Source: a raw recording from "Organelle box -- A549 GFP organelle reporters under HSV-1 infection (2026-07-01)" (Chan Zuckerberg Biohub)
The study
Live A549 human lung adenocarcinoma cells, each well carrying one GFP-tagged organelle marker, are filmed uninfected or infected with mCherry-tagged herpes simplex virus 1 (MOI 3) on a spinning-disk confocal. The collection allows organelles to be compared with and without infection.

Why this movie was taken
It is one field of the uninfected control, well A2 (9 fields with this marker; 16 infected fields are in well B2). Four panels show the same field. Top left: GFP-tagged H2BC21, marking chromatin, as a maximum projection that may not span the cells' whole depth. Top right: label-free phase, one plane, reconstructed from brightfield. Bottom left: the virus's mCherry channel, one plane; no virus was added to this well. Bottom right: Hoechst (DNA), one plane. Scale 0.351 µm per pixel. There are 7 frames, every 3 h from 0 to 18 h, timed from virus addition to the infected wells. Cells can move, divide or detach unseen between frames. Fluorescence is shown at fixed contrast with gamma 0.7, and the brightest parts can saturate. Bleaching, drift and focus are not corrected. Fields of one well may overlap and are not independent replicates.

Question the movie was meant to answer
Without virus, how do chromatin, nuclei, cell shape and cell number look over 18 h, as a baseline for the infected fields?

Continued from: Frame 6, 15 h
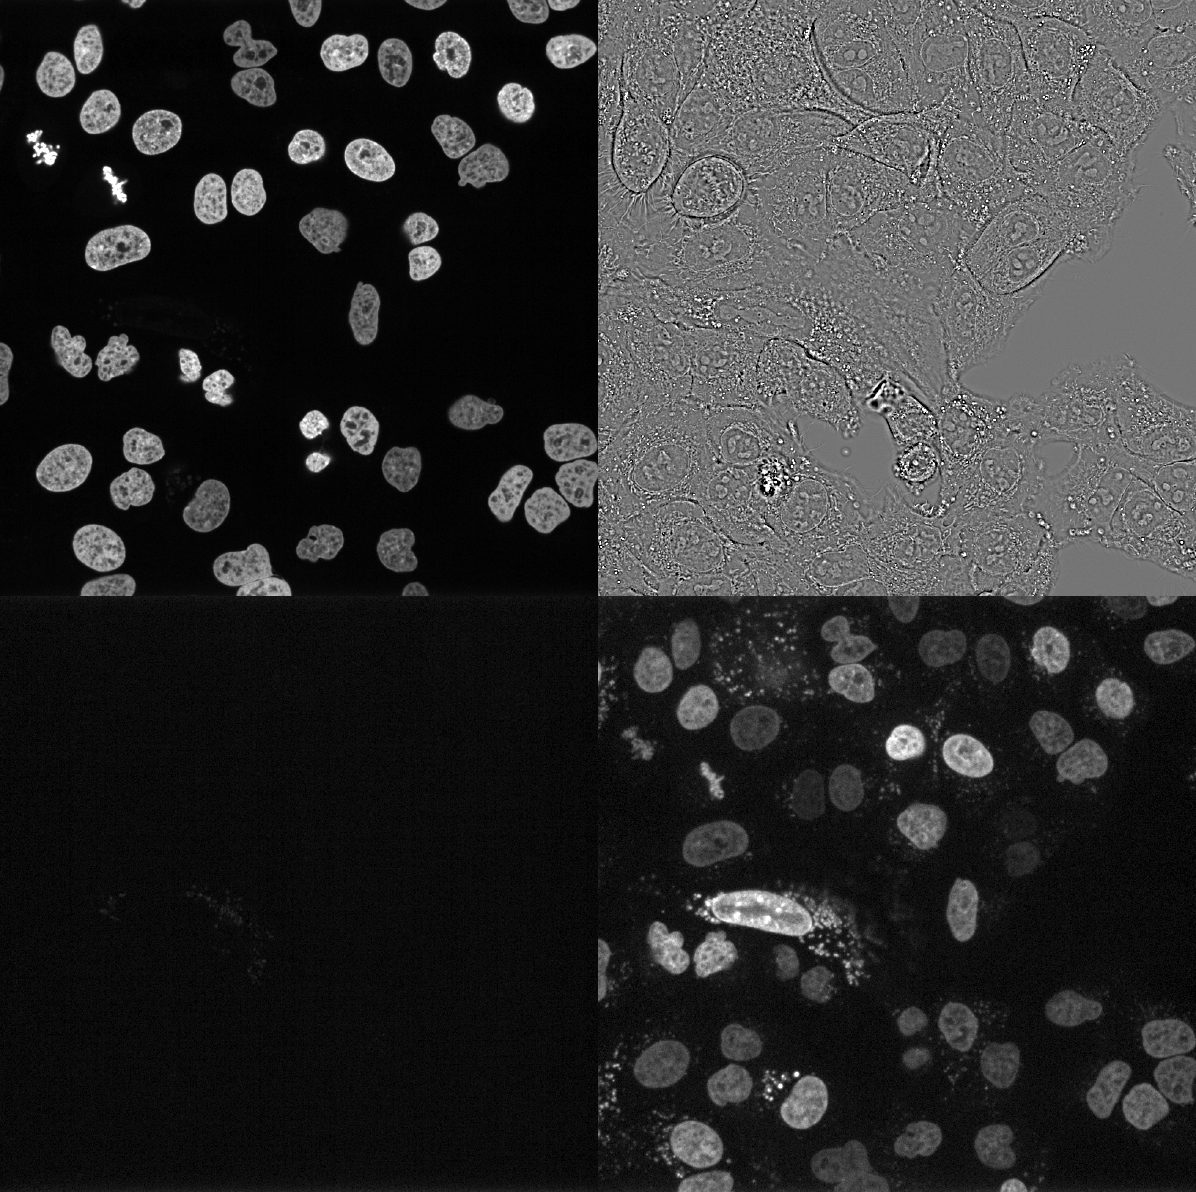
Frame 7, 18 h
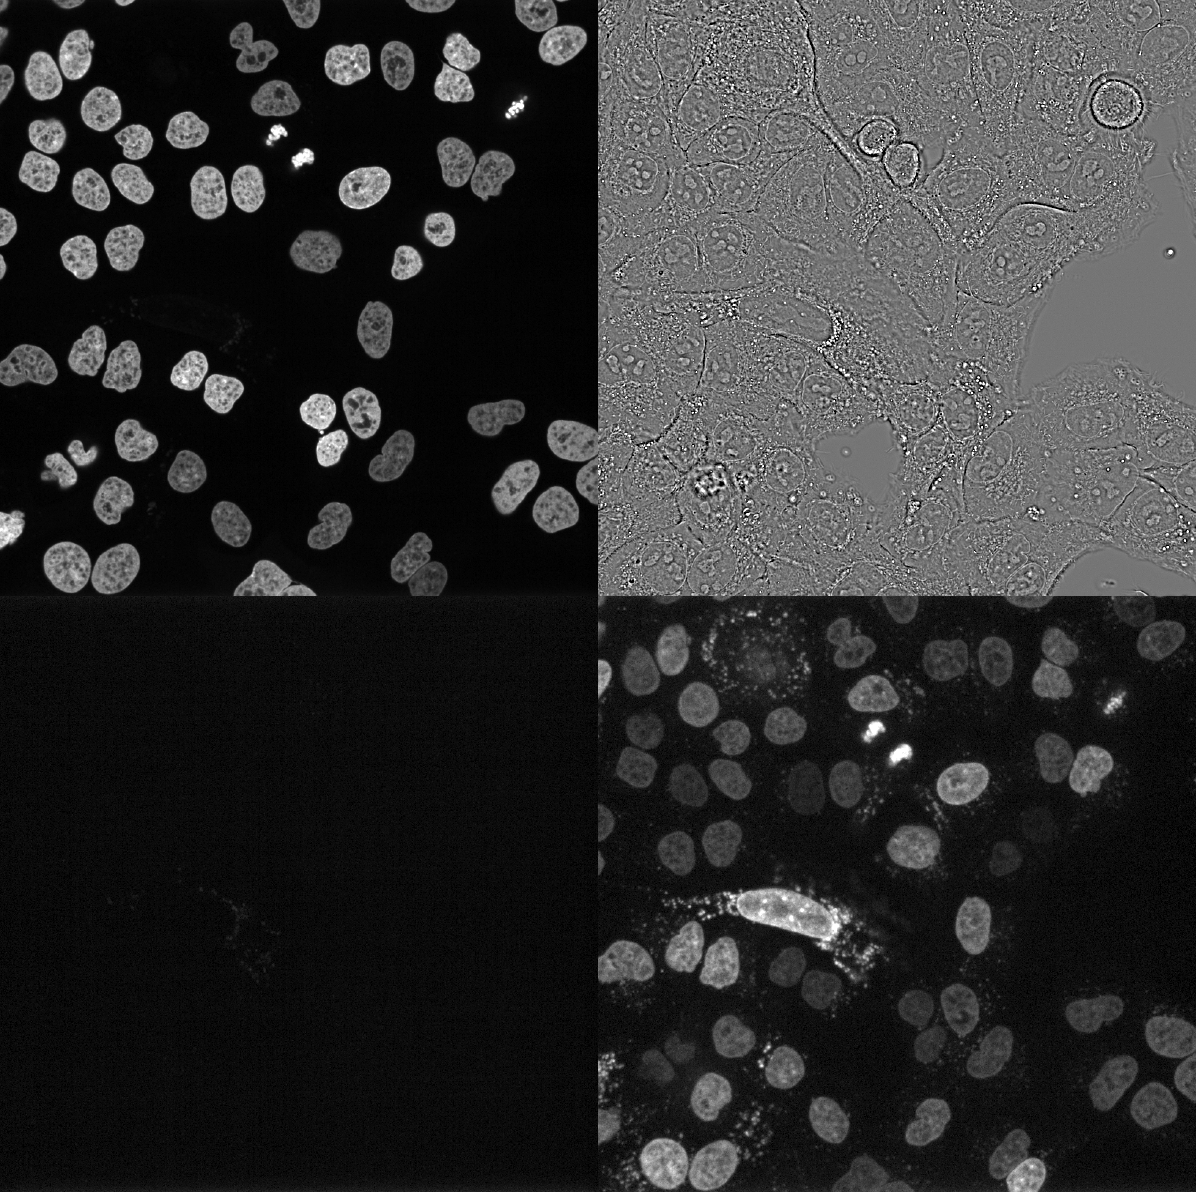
Division continues at least as fast as before. At the upper left, the two condensed cells and two neighbouring large nuclei have been replaced by four pairs of smaller, mottled nuclei, most likely their daughters. Near the top, a Hoechst-bright cell has reached late anaphase or telophase: two compact chromosome masses sit in two rounded, touching cells, the movie's clearest cytokinesis. At the upper right, a rounded cell holds a short H2B-GFP bar, probably a metaphase plate, and the nucleus beside it has become two smaller, touching ones. At the lower left, a single nucleus has given way to a crumpled, newly formed pair. The Hoechst-bright nucleus that lay beside the debris has been replaced by two smaller ones with equal H2B-GFP, probably also daughters.

The lobed pairs below the giant cell are fuller and smoother, as expected when G1 chromatin decondenses. The dense pair has also enlarged as its cells flattened, which argues against early death. The strand between them is gone and a tiny H2B-GFP dot sits in its place, possibly a micronucleus or bridge remnant.

The refractile debris has shifted, perhaps carried by neighbours. The giant cell never divided. Without virus, these cells crowd together by proliferating, and interphase chromatin still fills their nuclei.

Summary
These A549 cells spread, crawled and divided, turning separate islands into a more crowded, nearly continuous sheet: bare substrate fell from about 22% to 6% of the field. H2B-GFP followed their chromatin from mottled interphase nuclei through condensed chromosomes to small daughter nuclei that smoothed and enlarged. At 0 h no clear mitotic figure was visible. By 6 h, three small pairs pointed to divisions since 3 h; by 9 h, a crumpled pair had regained smooth outlines, mottling and nucleolar gaps.

Divisions were more frequent late. Two new daughter pairs and one rounded cell with condensed chromosomes appeared at 12 h. About seven new pairs appeared at 15 h, with two condensed cells, one probably in metaphase, and about seven more at 18 h, with one late anaphase or telophase and one probable metaphase. Most divisions are inferred across 3 h gaps. One very large, granular cell never divided. One cell probably died by 15 h, leaving refractile debris.

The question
The movie answers clearly for chromatin and cell shape, and partly for cell number. Interphase H2B-GFP stays mottled with nucleolar gaps and fills the nucleus from 0 to 18 h, without sustained displacement to the edge. Nuclei are round, oval or lobed; crumpling mostly accompanies recent division and smooths out (6 to 9 h, 15 to 18 h). Cells flatten and close gaps, rounding mainly for mitosis. Nuclei rise from just under 40 to about 65 (0 and 18 h), but migration across the edges contributes an unknown share. Another uninfected field of this well (A2, field 3) also crowds and keeps mottled chromatin. In one infected field (B2, field 9), by contrast, H2B-GFP forms peripheral rings by 12 h, cells round up and nuclei do not multiply.

Hoechst is a poor baseline for DNA amount: its median nuclear brightness falls by about half while H2B-GFP falls much less. Dye loss, bleaching and sharing between daughters could all contribute. One field cannot give a reliable division or death rate.

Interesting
1. The giant cell combines intense Hoechst staining, almost no H2B-GFP, no division and granules seen in several channels. It may be polyploid and senescent, with lipofuscin; I am moderately confident. SA-β-gal, p21, EdU and DNA-content measurement, plus unstained controls for the granules, would test this.

2. The daughters first seen at 6 h beside the open substrate inherit a Hoechst-dim signature and fade further by 18 h despite bright H2B-GFP, so low DNA content alone is an unlikely cause. Some fading is shared by the whole field. Dye efflux shared by sisters, perhaps through ABCG2, is plausible but uncertain; in other work, A549 cells that exclude Hoechst carry about 2.5 times more ABCG2 mRNA (PMC2234429). An ABCG2 inhibitor and fixed-cell DNA staining would separate efflux from DNA content. Their nuclei seem to share one outline at 15 and 18 h, so late cytokinesis failure is possible, but another pair of nuclei in one apparent outline probably belonged to separate cells. A membrane marker would check.

3. One pair of daughters is joined by a faint H2B-GFP strand at 15 h, and a tiny dot lies in the same gap at 18 h. This suggests a chromatin bridge or lagging chromosome that left a remnant or micronucleus; confidence is low to moderate, because the dot could be a separate fragment. Faster z-stacks, with lamin and centromere staining, would distinguish these.

